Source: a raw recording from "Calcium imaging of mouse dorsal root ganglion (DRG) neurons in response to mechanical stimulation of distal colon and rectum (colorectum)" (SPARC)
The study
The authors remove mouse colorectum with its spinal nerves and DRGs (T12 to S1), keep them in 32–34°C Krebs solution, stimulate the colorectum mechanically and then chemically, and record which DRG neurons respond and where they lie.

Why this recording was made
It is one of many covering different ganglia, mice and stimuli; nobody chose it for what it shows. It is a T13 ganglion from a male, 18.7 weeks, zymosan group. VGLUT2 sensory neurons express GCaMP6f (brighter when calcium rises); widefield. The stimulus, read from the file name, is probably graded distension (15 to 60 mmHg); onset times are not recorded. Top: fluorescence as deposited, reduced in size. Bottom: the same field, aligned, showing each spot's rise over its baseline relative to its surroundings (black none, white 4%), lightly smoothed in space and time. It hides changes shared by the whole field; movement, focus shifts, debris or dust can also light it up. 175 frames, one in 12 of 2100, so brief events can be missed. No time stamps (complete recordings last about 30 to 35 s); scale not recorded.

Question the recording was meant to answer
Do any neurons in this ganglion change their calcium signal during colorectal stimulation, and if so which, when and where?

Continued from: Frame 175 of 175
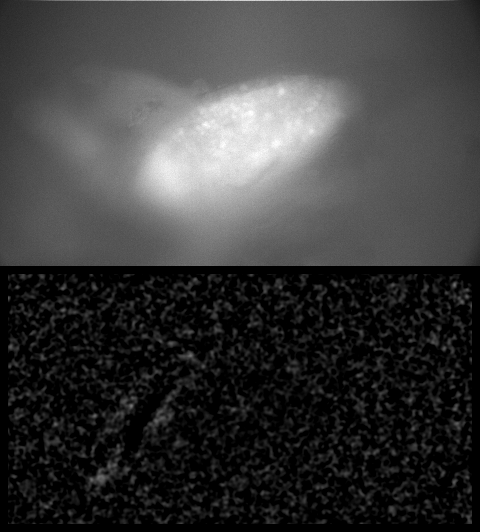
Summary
T13 sensory neurons carry signals from the periphery to the spinal cord. Spikes invading a soma open calcium channels and brighten GCaMP6f; pumps and mitochondria then clear the calcium. Times assume a 30–35 s recording.

Most visible neurons stayed near baseline. One central-lower neuron began with raised calcium, most of it gone by frame 23 (about 4–5 s), with a faint tail to about 50. A second, smaller neuron nearer the blunt end rose steeply at frames 26–29 (4–6 s), peaked around 36–45, had lost half its rise by 80 (14–16 s), held there to about 108 and was nearly back by 129 (22–26 s). It rose again from about 130, to roughly half its first height by 140–150 (24–30 s), and was falling as recording ended.

The whole ganglion was drawn out and released four times, at frames 29–54, 63–87, 95–120 and 127–152, each about 4–5 s and each further (about 0.2, 0.3, 0.5 and 0.7 of a soma's width). This is probably graded distension pulling through the nerve. Paired bands at the blunt end came with the onsets and long streaks after the releases, though that end also shifted on its own; thin arcs among the somata are dust shadows. None of these is firing.

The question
The movie answers this partly. Two neurons changed their calcium signal, at different times and places. The first, a bright soma in the central-lower ganglion, was active before the first pull and declined before it, so distension in this recording did not start it. The second, among small somata nearer the blunt end, is the stronger case: its two rises remain when the tissue is compared at matching positions. Yet its first rise began about half a second before the ganglion moved, no clear rise came with the second or third pull, and its second rise followed the onset of the fourth by a few tenths of a second. Low-threshold colorectal afferents respond at all four pressures and high-threshold ones from 30 mmHg (PMC6513768); this pattern fits neither well. In another distension recording of this ganglion, with almost the same four displacements, this soma showed no comparable rise. A distension response is possible but not shown. Weak, deep, brief or masked responses could be missed.

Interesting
1. The ganglion's own movement probably records the stimulus. Four evenly spaced, growing pulls match 15, 30, 45 and 60 mmHg steps; the other distension recording of this ganglion repeats them, whereas its mucosal shear recording shows four smaller pulls that do not grow. I am fairly confident of this link, not of exact pressures or delays. Logging pressure with each frame would settle it.

2. The second neuron kept its calcium raised for many seconds, across two releases, then lost it during the third pull and regained part of it in the fourth. Slow ongoing firing, adaptation or slow clearance could explain this. I am confident of the time course, not its cause. Recording spikes alongside full-rate imaging, and timing decay after evoked spikes, would separate these.

3. Each neuron followed its own schedule. They may be spontaneously active, perhaps promoted by zymosan, or serve organs other than the colon. Repeated pressure-logged distensions, long no-stimulus periods, retrograde colorectal tracing and saline-treated controls would test this.

